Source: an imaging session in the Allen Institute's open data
# A motor cortex cell that earned 231 rewards with almost no visible bursts

For 48 minutes, the brightness of one cell in a mouse's motor cortex controlled a water spout. The spout reached the mouth on 246 of 250 trials, even though the speed earned by a given brightness was cut 26-fold along the way. It looks like a cell being mastered. Yet that cell produced only four clear calcium transients, the brief flashes that mark bursts of spikes, and they did not favour the times when it had control of the spout. Noise and a brightening of the whole field of view were enough to deliver the water.

The cells with something to say about behaviour were its neighbours, which had no influence on reward. One flashed as licking began. One never flashed during licking. A third stayed brighter through the spout's approach and dimmed as the mouse drank. These signals are rare or faint, and they lie among far more widespread ones that came from movement of the brain and of the microscope's focus.

## The circuit and the task

Layer 2/3 of motor cortex is a recurrent network whose cells are active at different stages of preparing and making a movement. A brain-computer interface tests how flexible that network is by making reward depend on one chosen cell, the conditioned cell. In published work on this task, mice raised that cell's activity within tens of trials while most neighbours changed little. Brief bursts drove the spout, and most of its travel came in the last second before reward (Daie et al., 2026, bioRxiv preprint).

Here, 32 hand-picked cells were imaged 58 times a second, 120 µm deep in primary motor cortex, at about the top of layer 2/3. The mouse was a female of about six months, from a line carrying a Cre-dependent Cas9 gene. The records name no indicator, cell type, gene edit or stage of training. I assume the cells are neurons carrying a calcium indicator, and each cell's signal includes some light from the surrounding tissue.

Three minutes of rest were recorded before the task. Each trial began with the spout withdrawing 7 mm from the mouth, followed by a tone. The spout advanced whenever the conditioned cell was brighter than a fixed threshold, and faster the brighter it was. If it arrived within 10 seconds, a lick in the next two seconds released water. The threshold never changed, but the gain, the spout speed earned by a given brightness, was cut five times. All measurements below come from this one session.

## The conditioned cell brightened along with its neighbours

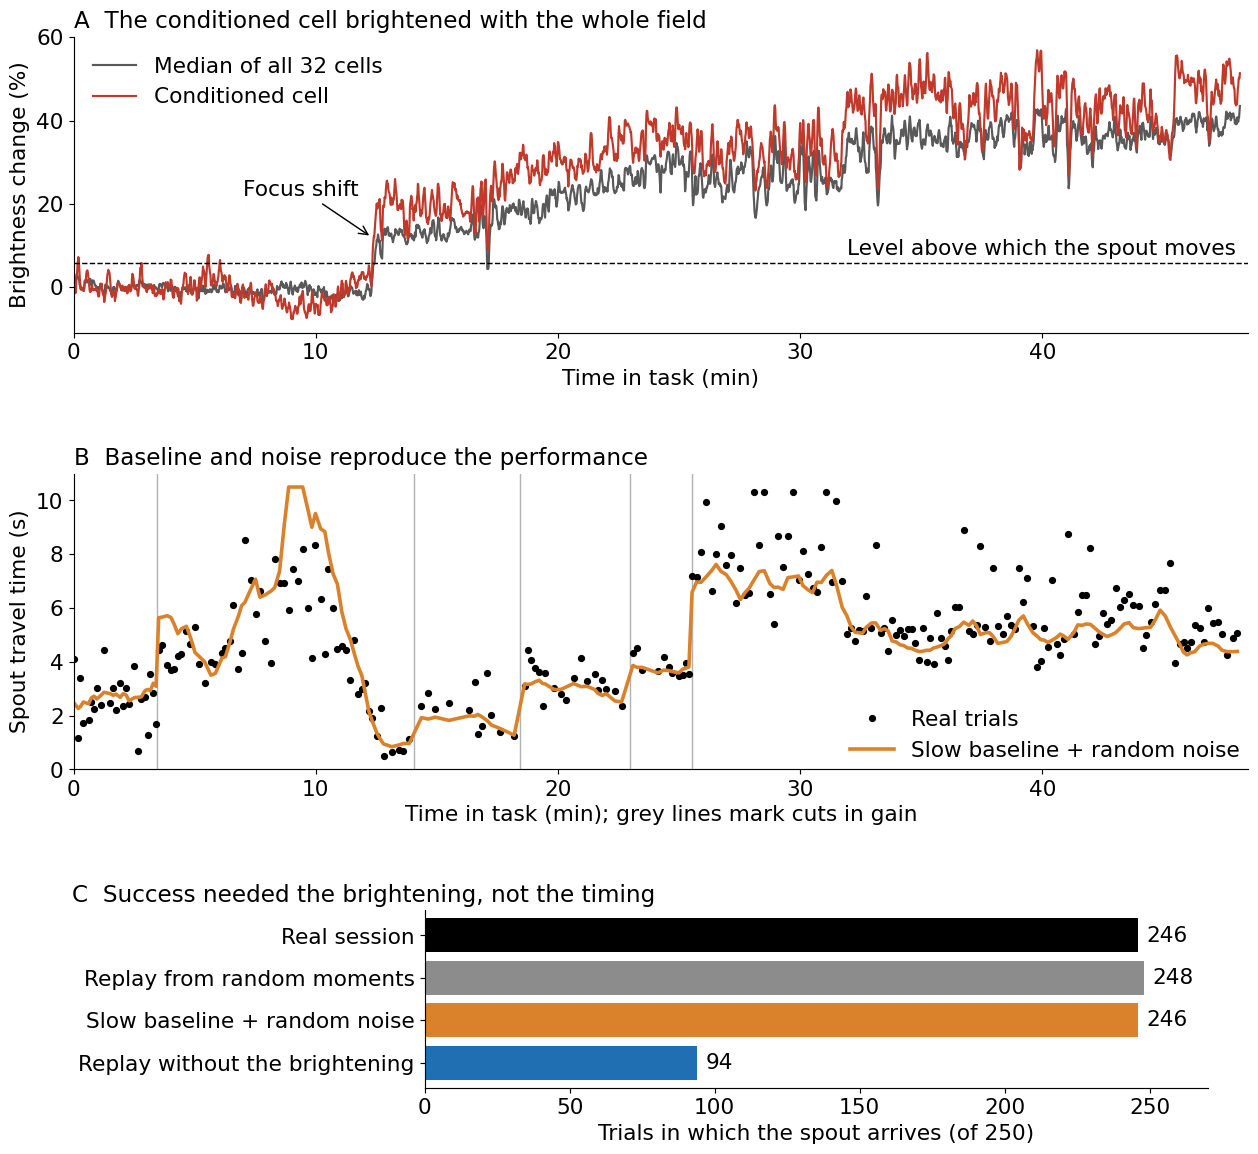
The conditioned cell began about 6% below threshold, while its brightness jittered by 13% from one frame to the next. In the first twelve minutes, 30% of frames were above threshold. Upward jitter advanced the spout and downward jitter could not pull it back, so noise worked as a ratchet.

Just after twelve minutes, the cell brightened by 19% in under a minute. The median cell brightened by 13% at the same time (panel A), and the microscope's estimate of focal depth moved by about 7 µm. Spout travel time fell from a median of 3.2 seconds in the preceding minute to 0.7. The field then kept brightening, for unknown reasons. By the end the conditioned cell was up 45% and the median cell 39%, and nine neighbours had gained more than the conditioned cell. Over the last 23 minutes it was above threshold in 98% of frames.

The timing of its fluctuations hardly mattered. Replayed through the task's rule from random moments near each trial, its signal brings the spout home 248 times out of 250. Its minute-long average plus random noise succeeds 246 times and predicts the real travel times with a correlation of 0.80 (panels B and C). With the slow brightening removed, only 94 trials succeed, and none of the 156 at the three lowest gains. The brightening was needed only because the gain was cut: at the opening gain, 249 succeed without it.

One stretch looks especially like learning. At the lowest gain, median travel time fell from 7.6 seconds in the first 30 trials to 5.1 in the next 30. But 29 of the 32 cells brightened over that stretch, and baseline plus noise gives nearly the same improvement, from 7.0 to 4.8 seconds. Nor did the spout make the final dash seen in the published work. The last second held 21% of its travel, against 20% for constant speed.

A little evidence points the other way. In the minutes before the focus shift, the cell brightened by 7% while the median cell did not, and travel time halved, although three neighbours gained as much. At the lowest gain, replays starting at the real tones were 3% faster than those starting at random. This may be because the cell dimmed after licking, which fell mostly outside the approach. Across the session it was no brighter during the approach than at other lick-free times. A slow rise in its firing could also hide within the general brightening.

The probable account is that this circuit had no need to change. Reward came regardless of any visible burst, so nothing singled out the conditioned cell. The session therefore says little about whether this mouse could have learned.

## Clear transients were rare, and three cells produced half of them

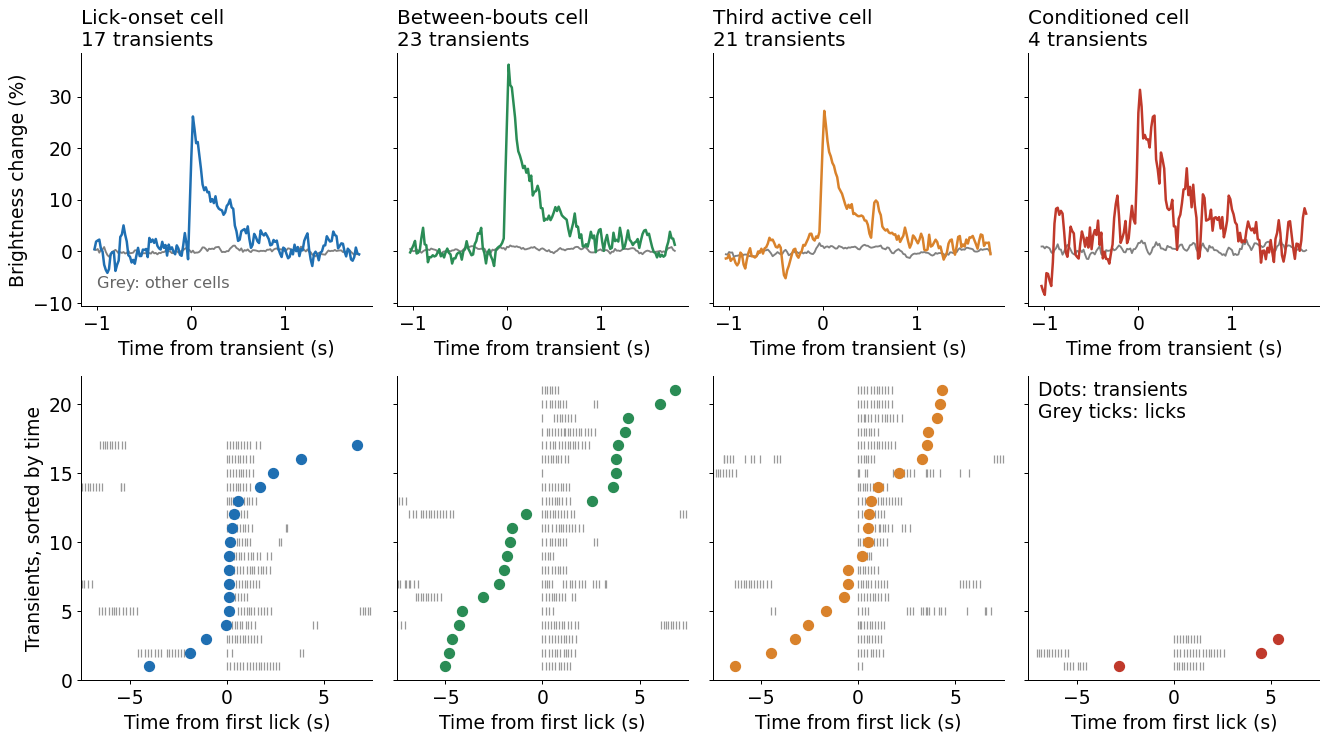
The 32 cells produced 128 clear transients, counting rises that stood at least 4.5 times above the noise and were not shared with neighbours. Only seven downward events met the same standard, and noise alone would give about 20 upward ones. A typical transient raised its own cell's brightness by 25% while the other cells changed by 0.5%. This excess of upward flashes is what bursts of spikes should produce. Their isolation and sharp rise in the figure are weaker evidence, because they were sought by those features. The lower panels omit three that fell far from any bout of licking.

Three cells produced 61 of the 128, each at about one transient every two to three minutes. The median cell had two or three in the whole session. The conditioned cell's four all fell between trials. A looser standard, which admits about four noise events per cell, gives it twelve. Three of these fell during the approach, which filled 42% of the session.

The population as a whole showed no surge during the approach. There were 32 transients while the spout was travelling and the mouse was not licking, against 47 expected from shifted timing, a shortfall that vanishes under other definitions of a transient. The second just before licking held no build-up either, with 10 transients against 12 expected.

These counts are not firing rates. Single spikes were very likely lost in the noise, leaving only the largest bursts visible. Uneven activity is usual in superficial cortex, but so few events may also reflect a weak indicator signal or unhealthy cells. With no control animal, none of it can be attributed to the Cas9 line.

## Two active cells took opposite sides of licking

Licking filled 19% of the session. One of the three active cells placed 11 of its 17 transients there, where about three would be expected (p < 0.001). Nine fell between 0.1 seconds before and 0.4 seconds after the first lick of a bout. Three of these came more than 0.6 seconds ahead of the water, so the cell seems to follow the start of licking more closely than the reward. It was precise but rarely visible, marking only nine of 275 bouts.

The brain moves at that same moment, which is a reason for caution. However, movement was no larger on those nine bouts than on the rest, and the cell's average change at lick onset was under 3%, about a tenth of a transient.

The second cell did the opposite. None of its 23 transients came during licking, against 4.4 expected (p = 0.016). By the looser standard the count was none of 34, against 6.6 (p = 0.002). Its signal was no noisier during licking, so a transient would have been just as easy to see. The third cell showed no consistent preference.

My guess is that the lick-onset cell receives a copy of the command to lick, or touch from the tongue and jaw. The between-bouts cell may be inhibited during licking, or may belong to another movement that stops while the mouse drinks. Both descriptions rest on a few dozen events.

## Two cells dimmed as the mouse drank, but only one answered the start of a trial

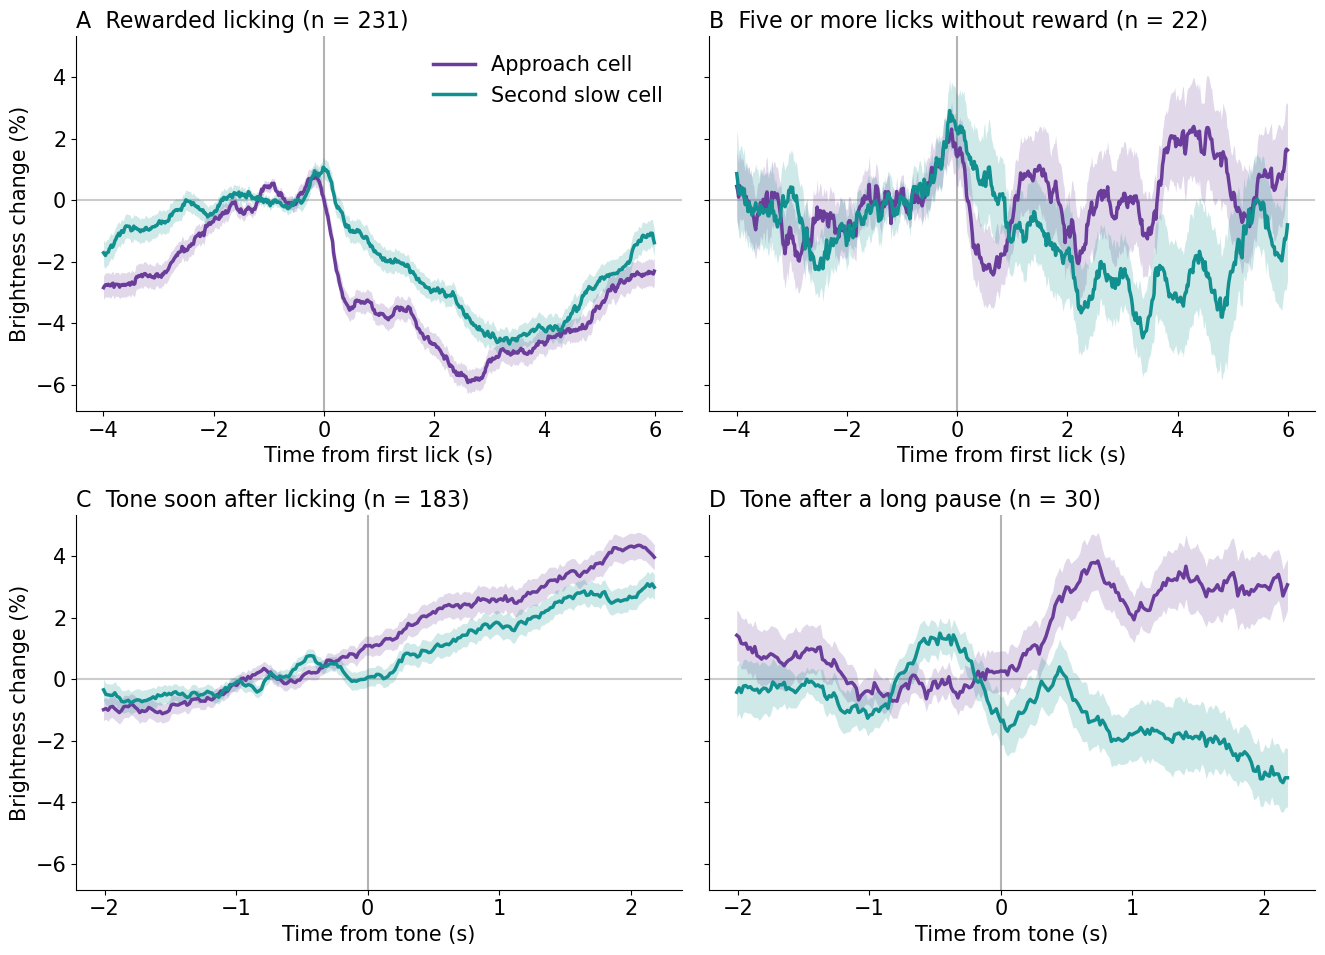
Two other cells carried a slow signal with almost no distinct transients. Between 2 and 3.5 seconds after the start of a rewarded bout, they had dimmed by 8.3% and 6.0%, while the median cell was back at its earlier level. After discounting what they shared with the other 30 cells, drops of 5.8% and 4.2% remained. These are the signals in the figure, where shading shows the standard error. The first cell made much of its drop within half a second, and the second sank over about three seconds (panel A).

Licking alone seems enough to dim the second cell. Many unrewarded bouts were brief, but 22 ran to five or more licks and were about as long as rewarded ones. After these, the second cell had dimmed by 3.1% (p = 0.013). The first dipped briefly and was then only 0.6% down, within measurement error (panel B). Most of these bouts fell between trials, so its lasting drop could follow either the water or the end of the approach.

On ordinary trials both cells climbed through the tone and towards the next lick, as though preparing it (panel C). But a cell recovering from the last bout would climb in the same way. The drifting field happened to supply a test. A trial could not begin until the conditioned cell was briefly dim, so its brightening imposed waits of up to 45 seconds. On 30 trials that began more than seven seconds after the last lick, the first cell still rose, by 3.3% (p < 0.001), and held that level. The second did not rise, and if anything fell, by 1.6% (panel D). Dips of the conditioned cell that started no trial brought no such rise.

So two similar ramps appear to have different sources. The second cell's looks like recovery from licking. The first, the approach cell, responds to the opening of a trial, whether to the tone, the moving spout or the mouse's own readiness. It also dimmed by 2.7% on twelve trials when the spout arrived and the mouse did not lick, though that could be chance (p = 0.10).

A steadily firing neuron that is driven during the approach and released at its end would behave this way. That remains a guess. Both cells were among the most sensitive to focus, and blood vessels can produce behaviour-locked changes even in cells carrying a fluorescent protein that does not sense activity (Yogesh et al., 2025, eLife).

## The cells' main shared signal followed the focal plane

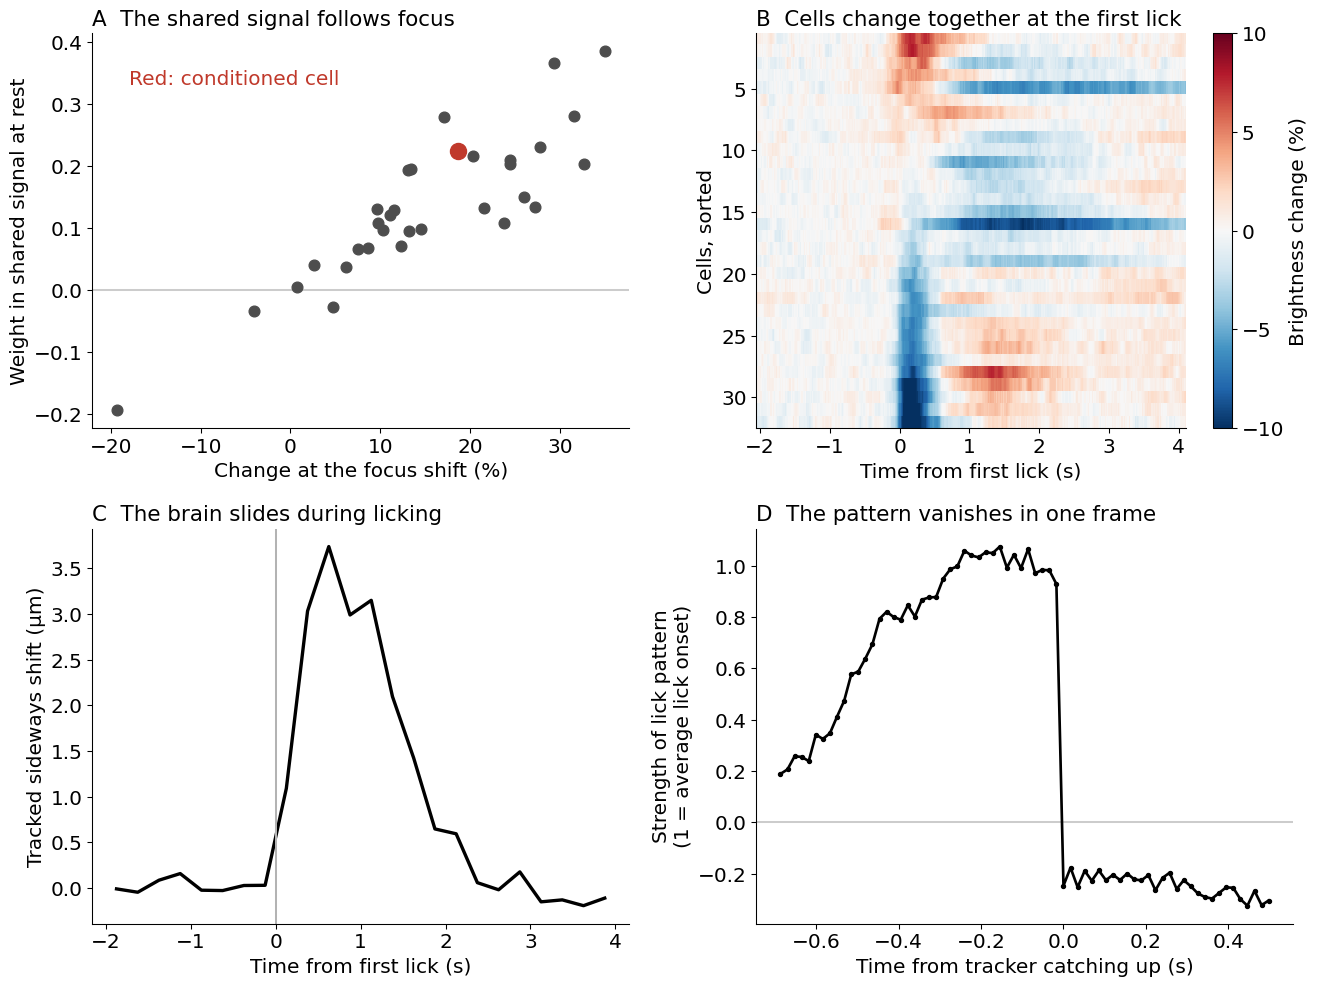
The cells rose and fell together over seconds, much as a coordinated ensemble would. One pattern held 32% of their slow variation at rest and 43% during the task after the focus shift. In that later period one cell ran against the rest, with a correlation of −0.71, as if they inhibited it.

The focus shift exposes the likely cause. How much each cell changed at that shift predicted its part in the shared pattern, with a correlation of 0.93 during the task. It did so even for the rest period, recorded more than half an hour earlier (0.87, panel A). The contrary cell was the one that dimmed most at the shift, by 19%. The pattern also followed the microscope's noisy depth estimate from moment to moment (0.47, against less than 0.07 by chance).

These cells probably sat at slightly different heights, so that one small vertical movement carried most of them into focus and one out of it. Such movement is known to mimic both excitation and suppression (Ryan et al., 2020, Journal of Physiology).

Much of this movement was probably the microscope's own. In the first twelve minutes of the task, the depth estimate drifted and the pattern had only a seventh of its later variance. After the shift the estimate stayed centred, and the pattern moved in abrupt steps, rarely less than three seconds apart. Of 217 large steps away from licking, 93% ran against the depth error of the preceding three seconds. An automatic focus correction chasing a noisy estimate would do this, and the shift may mark the moment it took hold.

The conditioned cell was fully part of this pattern. Its neighbours predicted 62% of its second-to-second variation in held-out stretches, so much of what varied the spout's speed was common to the field.

## Most cells that seemed suppressed by licking were sliding sideways

After the focus shift, 18 cells dimmed reliably at the first lick and seven brightened, by amounts from −11% to +7% (panel B). Many then reversed about a second later. This resembles a motor command followed by a rebound. But the cells showed almost no order. The 17 largest responses all reached half size within a span of 0.15 seconds around tongue contact.

The brain slid about 3 µm sideways during each bout (panel C). The microscope tracked this movement but corrected for it only twice a second, so cells briefly slipped from the places where their light was collected. When the tracker caught up, the lick pattern vanished within one 17-millisecond frame, on average over 237 corrections (panel D). A calcium signal has no reason to end on the tracker's schedule. The later reversal probably reflects the correction overshooting and the brain sliding back.

The likely mechanism is force from the jaw and tongue. Some real activity may lie underneath, since in the first twelve minutes eleven cells brightened at lick onset and only two dimmed. But that early pattern resembled the later one (correlation 0.86), and it too fell when the tracker caught up. The rare transients were largely separate from this effect: only 10 of the 128 coincided with a tracker correction, against about six expected by chance.

## Licking followed the spout and faded late in the session

The mouse's behaviour was orderly even though its control was doubtful. Across 233 trials, first contact came 0.9 seconds later for each extra second of spout travel (correlation 0.97). It preceded the spout's arrival on 82% of those trials, and the median lead was 0.32 seconds. Much of this is built in, because the tongue reached the spout only over about its last 2 mm, and licks into empty air went unrecorded. But the cells' lick pattern appeared only about 0.2 seconds before contact, which suggests that the mouse waited for the spout.

In the first 50 trials, the tongue met the spout a median of 1.0 mm before the end of its travel. In the last 50, that distance was 0.09 mm. Licks in the three seconds after reward fell from nine to six, and 14 of the 15 uncollected rewards fell in those last 50 trials. Fading thirst is the probable cause. The conditioned cell kept bringing the spout in on every one of those trials, including the ones on which the mouse did not lick for its water.

